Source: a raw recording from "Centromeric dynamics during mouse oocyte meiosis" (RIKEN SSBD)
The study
The collection holds confocal time-lapses of mouse oocytes in meiosis, on SUMO, PIAS ligases, Sgo2 and PP2A at centromeres, and on centromeric cohesion.

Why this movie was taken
It is one of four listed recordings of oocytes expressing mNeonGreen-PIAS1(dn)-CENP-C, alongside four of mNeonGreen-CENP-C, presumably the control. PIAS1(dn) is the dominant-negative C350S form of this SUMO ligase; CENP-C is a centromere protein, so the fusion is presumably meant to bring it to centromeres. Green is the fusion; magenta is H2B-mCherry (chromosomes). Single fluorescence panel, without transmitted light: a maximum projection of 10 planes 2.7 µm apart, so depth is lost and objects at different heights overlap. 0.068 µm per pixel, field 30 µm; 45 frames about 20.1 min apart, 0 to 882.5 min, 3 of them missing and black. The meiotic stage at the first frame is not recorded, and no treatment time is given. Jumps of the whole field are probably the microscope re-centring. Frames are smoothed, gamma 0.8, with one fixed contrast per channel for this movie alone, so a weak channel can show mostly background; bleaching is uncorrected. The recording was not chosen for what it shows and may be uneventful.

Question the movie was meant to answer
How do the chromosomes and the green fusion behave over time in an oocyte expressing PIAS1(dn)-CENP-C?

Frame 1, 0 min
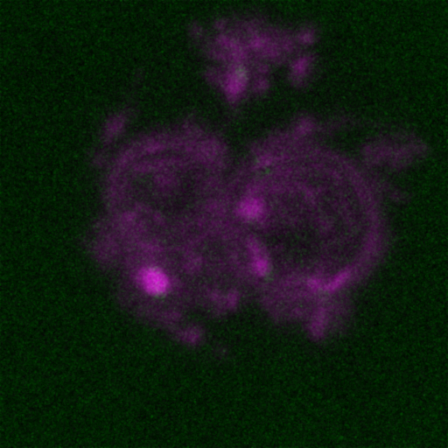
The system is a mouse oocyte in meiosis I. Its 20 bivalents, pairs of homologues joined by crossovers and cohesin, normally condense when the nucleus (germinal vesicle) breaks down, gather on a spindle, and separate at anaphase I, with one set going to a polar body. Sister centromeres must stay joined until meiosis II, which in other work depends on Sgo2 and PP2A protecting centromeric cohesin. PIAS1 attaches SUMO to proteins. Fusing its ligase-dead form to CENP-C should place it at centromeres, presumably to test whether SUMO ligation there matters for chromosome behaviour.

The oocyte appears to be still in prophase I, with an intact germinal vesicle. H2B-mCherry marks diffuse, uncondensed chromatin wrapped around two dark, round bodies roughly 8–10 µm across, most likely nucleoli, resembling the "surrounded nucleolus" state of fully grown oocytes. No separate bivalents are resolved. The compact, bright H2B spots on and between these rims are probably chromocentres, where the heterochromatin beside centromeres clusters.

The fusion is expressed but mostly outside the nucleus: its even haze is about a tenth weaker over the chromatin than in the surrounding cytoplasm, so an intact envelope is probably holding most of it out. Two sibling oocytes with this construct show the same exclusion more strongly, whereas one expressing CENP-C alone has the protein in the nucleus, in bright foci. The half-dozen faint specks here, several at H2B-bright spots, are probably centromeres that a little fusion has already reached.

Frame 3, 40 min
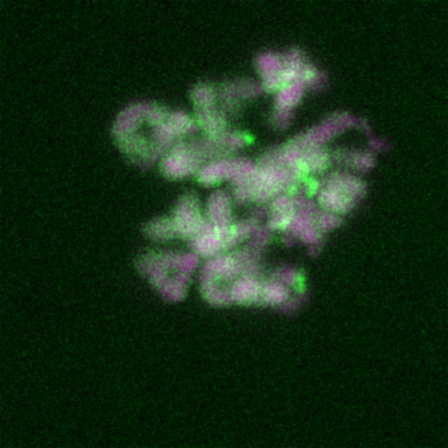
The oocyte has resumed meiosis: within 40 minutes its diffuse chromatin has condensed into thick bivalents, and the nucleolus-like bodies it surrounded are gone. The nuclear envelope has almost certainly broken down, although nothing here labels it. In other work, Cdk1 activation drives both breakdown and condensin-dependent compaction. Ring- and cross-like outlines fit homologues held by crossovers. The bivalents lie in a loose group without a metaphase plate, as expected in early prometaphase.

The fusion is now clearly on the chromosomes. Its brightest foci, some at chromosome tips, are probably centromeres, because mouse chromosomes are telocentric; some foci clump where bivalents meet. It also coats the arms, so its targeting is not exclusively centromeric. CENP-C without PIAS1 coats arms at the same stage in a sibling control, so an excess of CENP-C is enough to explain the coat and DNA binding by PIAS1 is not needed. Compaction concentrates both labels, but the fusion has risen far more than H2B. The simplest reading is that envelope breakdown let the cytoplasmic pool reach the chromosomes, although continuing synthesis may add to it.

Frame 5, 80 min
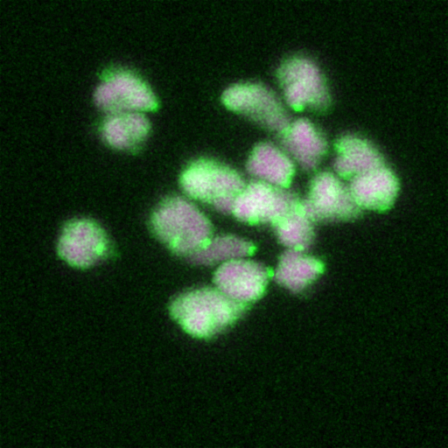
The oocyte is still in early prometaphase I, and its bivalents have compacted strongly. The loops and crosses have closed into smooth, thick ovals about 3-4 µm across, probably through continued condensin-driven shortening. About 18 bodies can be distinguished, which fits 20 bivalents with some overlapping, so there is no sign that homologues have separated. They have moved apart into a scattered group, with three several micrometres from the rest and no plate. In other mouse oocytes, newly assembling microtubules spread bivalents before they congress; that may be happening here, but the spindle is unlabelled.

The fusion now forms small, discrete foci at many bivalent ends, strengthening their identification as centromeres. Several bivalents show two foci, as expected when each homologue brings its own pair of sister centromeres. The arm coat has also strengthened relative to H2B, forming a rim around it, while the cytoplasmic haze has faded by about a fifth since 40 min. That fits fusion passing from the cytoplasm onto chromosomes, though bleaching would also dim the haze and new synthesis is not excluded. The rim may reflect binding at the chromosome surface. Many foci are saturated here, so the centromeric share is underestimated.

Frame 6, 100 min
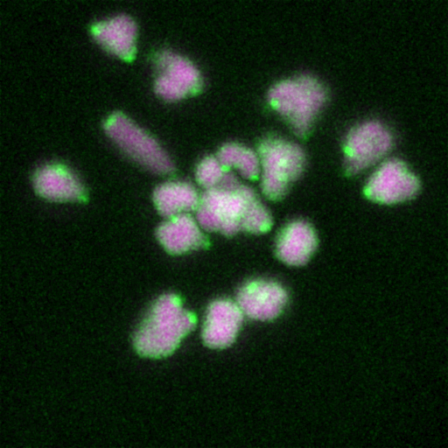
The oocyte remains in prometaphase I, and its bivalents are still dispersing rather than congressing. The group has widened from roughly 23 by 19 µm to 26 by 23 µm, with many bivalents now standing alone around a smaller central cluster. About 17-19 bodies can be distinguished, so homologues still appear paired. In other mouse oocytes, a growing microtubule ball pushes bivalents outward to its surface before they form a belt; that may be under way here.

Fusion foci now cap the pointed corners or opposite ends of several bivalents. This fits homologous centromeres facing apart, and perhaps early kinetochore pulling, although shape alone cannot show attachment. One slender bivalent, about 6 µm long, is probably a rod held by a terminal crossover.

The arm coat has weakened relative to H2B while the foci persist, so its earlier rise was not steady accumulation. Weakly bound fusion may be leaving the arms while the centromeric pool is held more firmly, though a change in focus could contribute.

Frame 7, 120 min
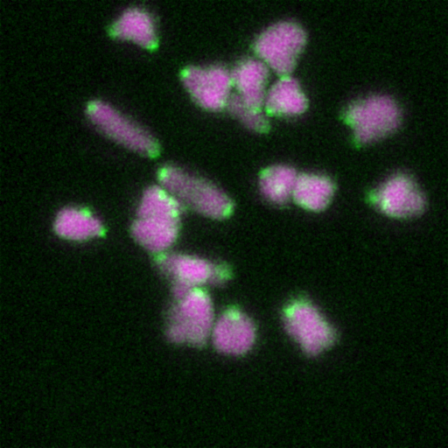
The oocyte is still in prometaphase I, and its bivalents have reorganised into a loose, irregular ring. The central cluster has broken up, leaving a space several micrometres wide. Most fusion foci on the surrounding bivalents face this space, while the arms point outward. In other mouse oocytes, a microtubule ball gathers chromosomes on its surface as a "prometaphase belt", with kinetochores inward and arms outward; an unlabelled spindle probably occupies this gap. The earlier reading of homologous centromeres facing apart now fits only some bivalents, because in others both foci lie on the same inward side.

Two rods, each about 5 µm long, carry foci at both ends, and a cross-like bivalent has drawn-out ends tipped with fusion. Their homologous centromeres are probably under some opposing pull, though stable biorientation is unproven. About 18-20 bodies remain, so homologues still appear paired.

The fusion coat has faded further from the arms while its foci persist, making the pattern increasingly centromeric.

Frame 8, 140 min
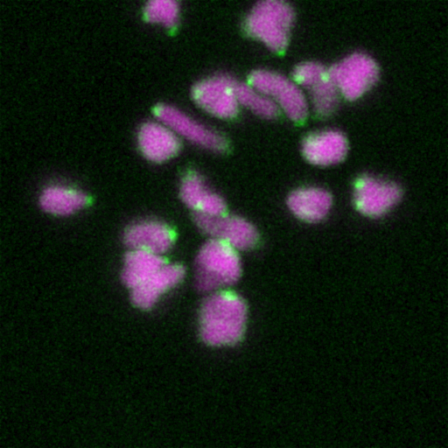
The oocyte is still in prometaphase I, and its bivalents have rearranged without congressing: they remain spread over about 24 µm, with no plate. Several outer bivalents still point their fusion foci toward the interior and their arms away, which supports the belt-like arrangement. The ring itself is less regular, with bivalents now occupying part of the central space and few left on one side.

Slender bivalents, several about 4.5-6 µm long, now lie mostly in and near the middle, and at least four share roughly the same tilt. Some carry fusion at both ends, so their homologous centromeres are probably being drawn apart along a common axis, perhaps as the unlabelled spindle begins to become bipolar. In other mouse oocytes, spindle elongation stretches the inner bivalents before the outer ones (PMC12457643). Projection could exaggerate that alignment. Compact bivalents farther out keep both foci on one side, suggesting they are not yet bioriented.

About 19-20 bodies are distinguishable, so homologues still appear paired. The fusion's arm coat is still draining, down by about a quarter relative to H2B since 120 min, while its foci dim only by about a tenth, so its pattern is becoming more centromeric.

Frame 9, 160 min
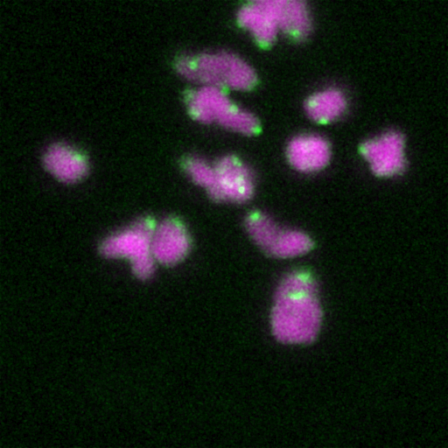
The oocyte is still in prometaphase I, but bipolar organisation of its bivalents is becoming clearer. Several slender bivalents, about 5 µm long, now stack in a column through the middle of the group. Their long axes share a tilt across that column, and some carry fusion foci at or near both ends. Homologous centromeres are probably being drawn apart along one spindle axis, so this may be the beginning of a plate, although projection could flatter the alignment.

Congression is far from complete. Bivalents on both flanks remain compact, and several keep their foci toward the interior, as before biorientation. The group still spans about 24 µm. Two bivalents at one end have slid together, their foci still pointing inward, and shifted about 5 µm relative to an outlying bivalent that barely moved.

Overlap and cropping limit the count to about 16-18 bodies, with no sign of homologue separation. The fusion remains centromere-enriched over a weak arm coat.

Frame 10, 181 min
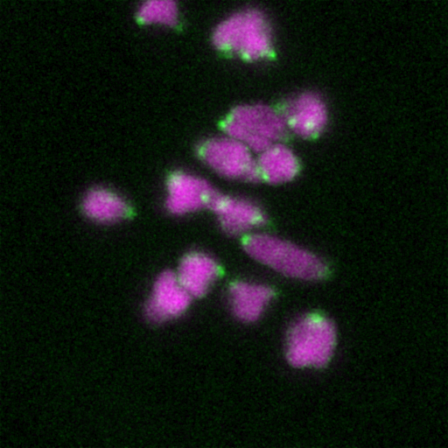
The oocyte is moving further into bipolar prometaphase I, as its bivalents draw in toward the central column. Along the direction in which the slender bivalents point, probably the spindle axis, the visible group has narrowed from about 24 to 17 µm. The flank that held three separate compact bivalents is now nearly empty, probably because most of them have joined the column. On the other flank, the outlying bivalent has moved only about 1 µm nearer the column, with its fusion focus on a tapered, column-facing tip, which fits a kinetochore pulled along microtubules.

One bent rod has straightened and lengthened from about 5 to 6 µm. Its end foci, one bright and one faint, are probably homologous centromeres under increasing opposing tension, though rotation into the imaging plane could contribute.

Congression remains incomplete: bivalents beyond both ends of the column stay compact with inward-facing foci. A body that overlapped another now stands clear, with two foci at its corners. Only 14-16 bodies are distinguishable because of overlap and cropping, with no sign of homologue separation. The fusion keeps leaving the arms, by about a fifth relative to H2B since 160 min, and dims much less at centromeres.

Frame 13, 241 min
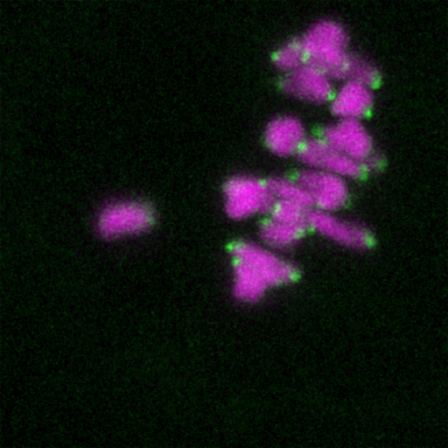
The oocyte has reached late prometaphase I, with most bivalents now congressed into an irregular metaphase plate. By 201 min bivalents were closing on the column from both flanks, some with a fusion focus leading and others carrying one focus toward the column and one toward the pole side. Excluding one outlier, the group has now narrowed along the presumed spindle axis from about 17 to 11 µm. Many bivalents lie roughly parallel across the plate, several with fusion at opposite ends, as expected when homologous kinetochores are pulled toward opposite poles. Congression is imperfect: compact bivalents still bulge from one face.

One bivalent lies about 11 µm from the plate's midline, with faint fusion on its plate-facing end. It is probably near a spindle pole and not bioriented, its kinetochores held poleward and its arms pushed outward. Three bivalents already stood off on that flank at 201 min, one at this level only about 5 µm from the midline, so it was perhaps driven outward in between; its identity cannot be traced across the 40-minute gap. Such stragglers also occur in oocytes expressing CENP-C alone.

About 16–17 bodies are distinguishable, with no sign of anaphase. The fusion has become still more centromeric, its arm coat having faded by about another third relative to H2B since 181 min.

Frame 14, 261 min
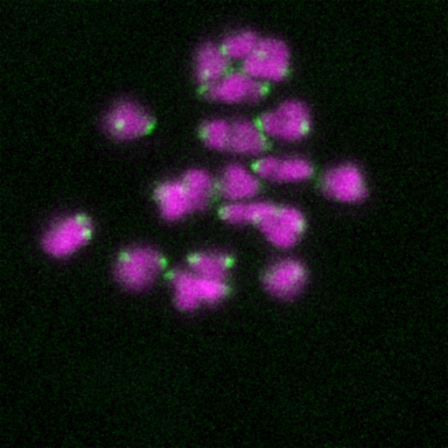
The oocyte remains in prometaphase I, and its plate has loosened: five bivalents now lie clear of the central column, on both flanks, where one did before. Excluding the persistent outlier, the group has widened along the presumed spindle axis from about 11 to 18 µm, so the earlier congression was not yet stable. Kinetochores probably lost or exchanged attachments; in other mouse oocytes, such errors are repeatedly corrected with Aurora B/C. Spindle rotation could also have exposed hidden bivalents, since the shared tilt has shifted.

The outlier now shows two foci on its plate-facing end, supporting a non-bioriented state with its arms outward. By contrast, several column bivalents remain stretched between opposite fusion foci, about 4 µm apart in one, so biorientation persists there. About 18–20 bodies are distinguishable, arguing against homologue separation. The fusion remains centromere-enriched; one recording cannot say whether it caused the loosening.

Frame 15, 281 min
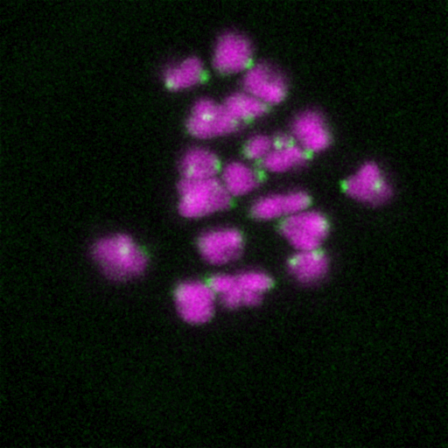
The oocyte remains in late prometaphase I, and most bivalents have re-gathered into the column, partly reversing the loosening at 261 min. Only one bivalent now lies clearly outside on each flank. Without these two, the group spans about 11 µm along the presumed spindle axis, against about 18 µm before, so displaced chromosomes can still be recaptured and congress. The farthest outlier probably moved inward or joined the column, but 20-minute gaps prevent tracing it.

The bivalent on the flank opposite it has become triangular, with a bright fusion focus on its plate-facing, tapered tip and another across its body. One kinetochore is probably being pulled inward, possibly as biorientation begins, though the bivalent has not moved closer.

Within the column, several bivalents still carry foci at opposite ends, about 4 µm apart in one, and their shared tilt has changed slightly, perhaps through spindle rotation. About 18–20 bodies are distinguishable, with no sign of anaphase. Fusion localisation is unchanged.

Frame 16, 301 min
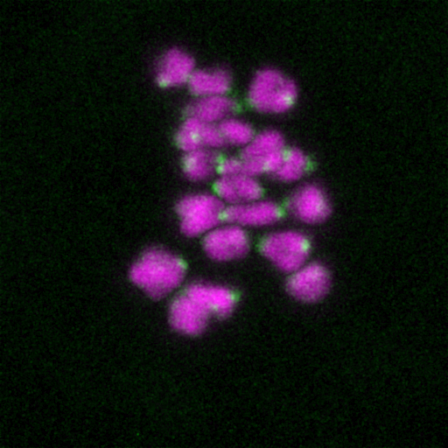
The oocyte has resumed congression: the two stray bivalents have been drawn toward the plate from opposite sides. Including them, the chromosomes now span about 13.5 µm along the presumed spindle axis, against 20 µm before, while their spread across the plate barely changed. The farther bivalent has moved in about 2.5 µm, still with a fusion focus on its plate-facing corner. The triangular one has probably advanced about 4 µm to the plate's edge, with its leading focus still facing inward. That supports the earlier suggestion that one of its kinetochores was being pulled inward, although its identity is inferred.

Within the column, two parallel bivalents carry clear fusion at both ends, about 3 and 4 µm apart, as expected for bioriented homologues. Their undiminished length argues against spindle tilting as the main cause of the narrowing. Compact bivalents still bulge from both faces, so this remains late prometaphase I. About 18–20 bodies are distinguishable, with no sign of homologue separation, and the fusion stays centromere-enriched.

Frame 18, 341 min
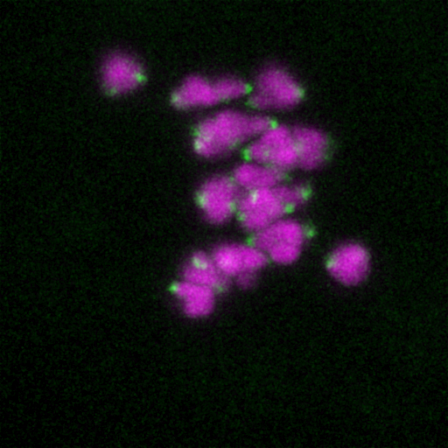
The oocyte is still in late prometaphase I. Its bivalents are trading places rather than settling on the plate: as one stray is captured, others slip out. By 321 min the farther stray from 301 min had merged with the group, while a bivalent at the plate's opposite end was pulling away. A second then separated from the other flank by 341 min. The central group still spans about 10.5 µm along the presumed spindle axis, but including the outliers the span has grown from about 13.5 to 18 µm. Both outliers keep their brightest focus on the plate-facing side, so they are probably not bioriented, with their arms pushed outward.

Within the column, biorientation is strengthening. One bivalent's foci have moved from about 3 to 4 µm apart and now protrude beyond its H2B mass, as expected under greater opposing pull, though rotation could contribute. Roughly 16–18 overlapping bodies remain distinguishable, with no sign of anaphase. Unstable attachments at the strays could be sustaining a checkpoint delay, but neither is measured. The fusion remains centromere-enriched.

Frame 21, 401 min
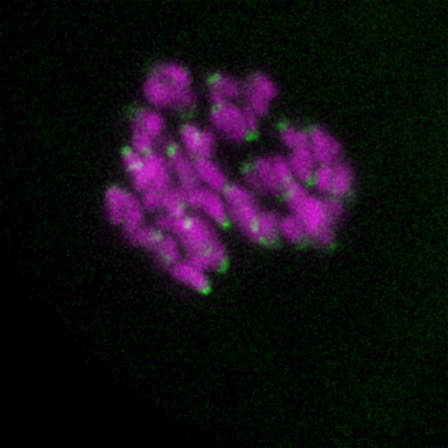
The oocyte appears to have captured its strays and stretched most bivalents into late prometaphase or metaphase I alignment, while its spindle turned. Three bivalents lay clear of the column at 361 min, one newly displaced, but none remained far from the group at 381 min. Several peripheral bivalents then carried fusion on opposite sides, as expected for newly bioriented homologues.

By 401 min many slender bivalents share a steeper diagonal axis around an off-centre gap about 3 µm wide. This probably shows a tilted, ring-like plate seen obliquely, so the wider outline need not mean renewed scattering. Anaphase I is not convincing: fusion-tipped ends in the larger group still point toward the gap rather than all leading poleward, although overlap could hide individual homologue separations.

Cytoplasmic fusion haze now ends at a diagonal boundary, probably the oocyte's edge, about 9 then 7 µm from the nearest chromosomes. Spindle migration toward the cortex would explain this, but tilting could contribute. Fusion remains centromere-enriched.

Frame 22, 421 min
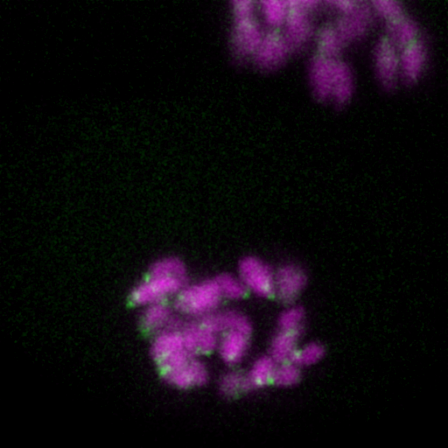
The oocyte has gone through anaphase I: within one 20-minute interval, its single chromosome group became two sets. About 10 µm of chromosome-free space separates their nearest arms, with no laggard or bridge visible. Chromosome shape also favours anaphase. In the partly cropped set, V-shaped or split bodies trail paired arms toward the other set. In the complete set, several bodies likewise trail arms across the gap, with fusion at their far ends.

This fits APC/C activating separase, which cuts arm cohesin, releases homologues and lets sister arms splay. Closely paired foci on some bodies are probably sister centromeres still held together by protected cohesin, so obvious sister splitting is not evident, although overlap and cropping prevent counting dyads. The earlier wandering bivalents therefore did not block anaphase onset.

The cell already seems to be dividing around the two sets. The complete set lies in a body of fusion-filled cytoplasm about 20 µm deep whose haze ends sharply on both sides, one edge falling between the sets; this is probably a forming polar body or the furrow beside it, although the membrane is unlabelled and which set the egg will keep cannot yet be told. The fusion remains centromere-enriched, but signal along the chromatin has stopped falling and rises slightly relative to H2B.

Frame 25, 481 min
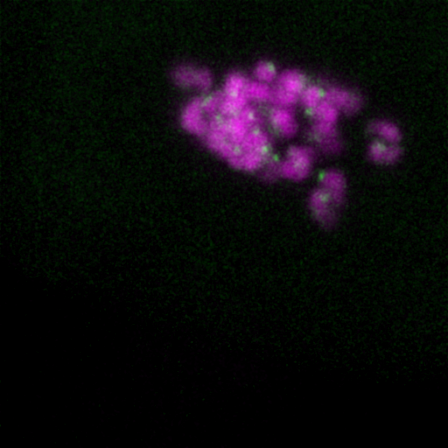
The oocyte has completed meiosis I and is entering meiosis II. By 441 min its retained set had clumped into a crescent about 10 µm long, with fusion foci concentrated along the edge facing away from the other set, as expected for centromeres led poleward. A dark band in the cytoplasmic haze between the sets marks the boundary with the polar body.

The fusion briefly returned to the whole chromatin. Relative to H2B, its signal along the chromatin roughly doubled from 401 min to 441–461 min, strongest in the retained clump, then fell by about half by 481 min. Oocytes expressing CENP-C alone show the same burst just after anaphase I, so it probably belongs to CENP-C and the cell cycle. Falling Cdk1 activity between the divisions may allow arm binding, but this is a guess.

The other set, probably the polar body's, loosened into a broad disc. By 461 min its chromatin lined a hollow, partly cropped shell about 10–12 µm across, perhaps around a nucleus-like compartment or pressed against the cortex; it is now out of view.

The retained crescent has opened within 20 minutes into distinct bodies spanning about 15 µm, consistent with prometaphase II. Two-lobed bodies on the periphery, with two nearby foci, are probably dyads whose sisters remain joined, but overlap in the main mass hides most of the others. Several lie clear of the group, so alignment has not yet occurred.

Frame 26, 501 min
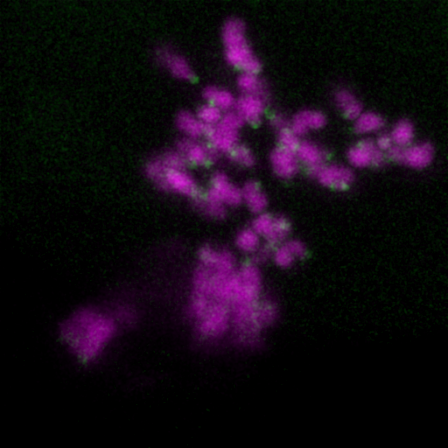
The egg-side chromosomes have scattered rather than aligned, as in a disorganised prometaphase II. The opened crescent has broken into many small bodies spread over about 19 by 17 µm, against 15 µm before. Short rods with fusion at the tip facing the group's interior suggest newly forming microtubules are holding centromeres in and pushing arms out, as seen before in meiosis I; the spindle is unlabelled.

More than 30 lobes are now distinguishable, well above the 20 dyads expected. Some are paired arms: one body carries two foci about 0.8 µm apart, fitting sisters still joined. Others are slender rods with a single focus, which could be separated sister chromatids or dyads seen edge-on. In other mouse oocytes, losing Sgo2 leaves meiosis I segregation correct but lets sisters fall apart at anaphase I (PMC5612927); partial loss of that kind is possible here.

The fusion has left the arms again, so mainly centromeric foci remain.

Two blurred chromatin masses lie at and beyond the egg's edge, about 6-7 and 4 µm across. They are probably polar-body chromatin back in view, now clumped and perhaps fragmented, but the larger one abuts the scattered chromosomes and may include some of them.

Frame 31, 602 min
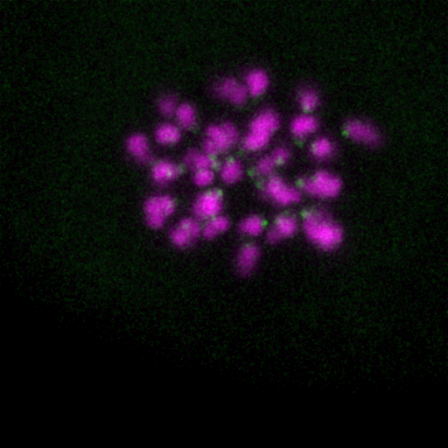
The egg is holding its chromosomes in a rounder prometaphase II array, but no edge-on plate has formed about three hours after anaphase I. The ragged group from 501 min drew together, lengthened briefly around 562 min, then spread into a rosette now about 17 by 14 µm. Many peripheral bodies point a fusion focus inward and their arms outward, as expected if spindle microtubules hold centromeres inside and push arms out. A wide plate viewed along the spindle axis could look similar.

About 27-31 bodies are now distinguishable, many of them short ovals with at most one visible focus, and only about 36 foci. In a similar ring soon after meiosis I, an oocyte expressing CENP-C alone shows about 21 bodies with about 43 foci, two per body, as expected for 20 intact dyads. End-on viewing could hide a sister's focus here but would not raise the count above 20, so many sister chromatids have probably separated early. Splayed dyad arms and dimmer foci remain partial alternatives; larger bodies may be intact dyads.

The mass at the egg's edge pulled away and opened into discrete, chromosome-like bodies, some with terminal fusion, before leaving view. It was therefore probably polar-body chromatin, individualised rather than simply clumped.

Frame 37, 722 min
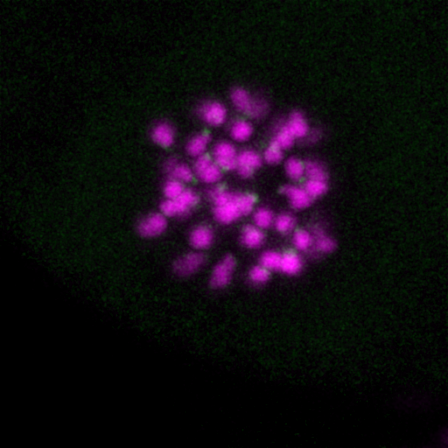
The egg is still failing to build a clear metaphase II plate five hours after anaphase I. Its chromosomes formed a ring around a gap at 682 min, then two strayed to opposite sides by 702 min. By 722 min no body lay far from a more compact rosette of about 13.5 by 13.5 µm. These rearrangements suggest microtubules continually move and recapture chromosomes without holding them in stable alignment. In two oocytes expressing CENP-C alone, chromosomes lay in a band or plate within about four hours of meiosis I, whereas a second PIAS1(dn)-CENP-C oocyte also kept a ragged group with strays.

Roughly 27-33 lobes are distinguishable, many of them round bodies about 1.5 µm across, some with no obvious partner beside them. Splayed dyads could account for some lobes, but isolated bodies fit separated sister chromatids better, so extensive premature separation seems likely. Single chromatids lack a sister kinetochore to pull against, which would explain the poor alignment; in other mouse eggs with centromeric cohesin degraded, chromatids likewise scatter and are partly re-aligned (PMC9858517). The comparison with the controls points to PIAS1(dn) weakening cohesion, but cohesin is not measured.

Fusion foci remain small and faint, several still facing inward.

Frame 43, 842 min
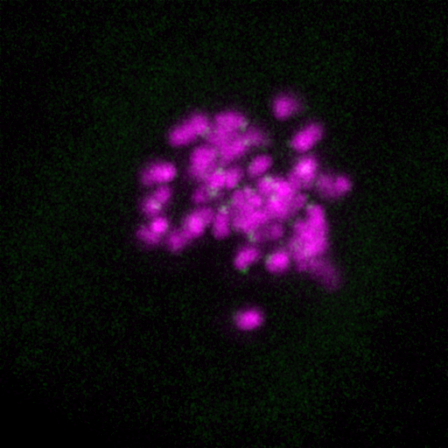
The egg is still in a prometaphase II-like state about seven hours after anaphase I, repeatedly losing and regathering chromosomes without holding a plate. Three rods strayed at 742 min, and the chromosomes regrouped by 762 min. From 802 min they crowded into denser masses while others escaped, reaching about 17 by 18 µm at 822 min. Now one body lies clear of the group, which measures about 14 by 13 µm.

Several displaced rods kept a fusion focus at the group-facing tip, so microtubules probably still hold their centromeres. Roughly 30 lobes were distinguishable at 762 min, still favouring early sister separation, but one stray at 822 min had two neighbouring foci at one end, suggesting some dyads remain joined. The crowding now prevents counting. A narrow gap through the group at 822 min did not develop into two sets, so anaphase II is unlikely.

The egg's visible edge has receded from about 5 to 9 µm from the nearest chromosome. They may have moved away from the cortex, but rolling or refocusing could explain this.

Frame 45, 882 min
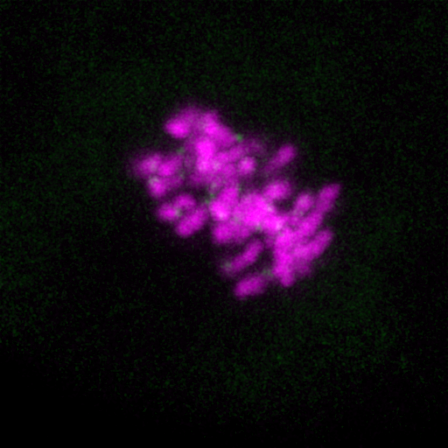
The egg is pulling its chromosomes into a partly aligned, bipolar array at the end of the recording, more than seven and a half hours after anaphase I. By 862 min no isolated chromosome remained in view and rods within a ragged wedge already shared a tilt; the group has since become a diagonal band about 13 by 9 µm. Many rods lie parallel across it, probably along the axis of an unlabelled spindle. Microtubules can therefore impose shared order, so the earlier disorganisation was not complete failure, though this may be transient.

The band is more ragged than a normal metaphase II plate but only a little thicker: about 8 µm by a measure that gives 5–7 µm in one oocyte expressing CENP-C alone and about 8 µm in another. What differs most is the delay, because those oocytes reached such order hours sooner after meiosis I. Some peripheral rods carry fusion at their outer tip, as expected for single chromatids pulled poleward without a sister's opposing force. One V-shaped body with fusion at its junction instead looks like an intact dyad, so sister separation is probably extensive but incomplete. No two sets have formed, so anaphase II is not evident. Faint centromeric fusion persists. The controls make a PIAS1(dn) effect more likely, but few oocytes are compared.

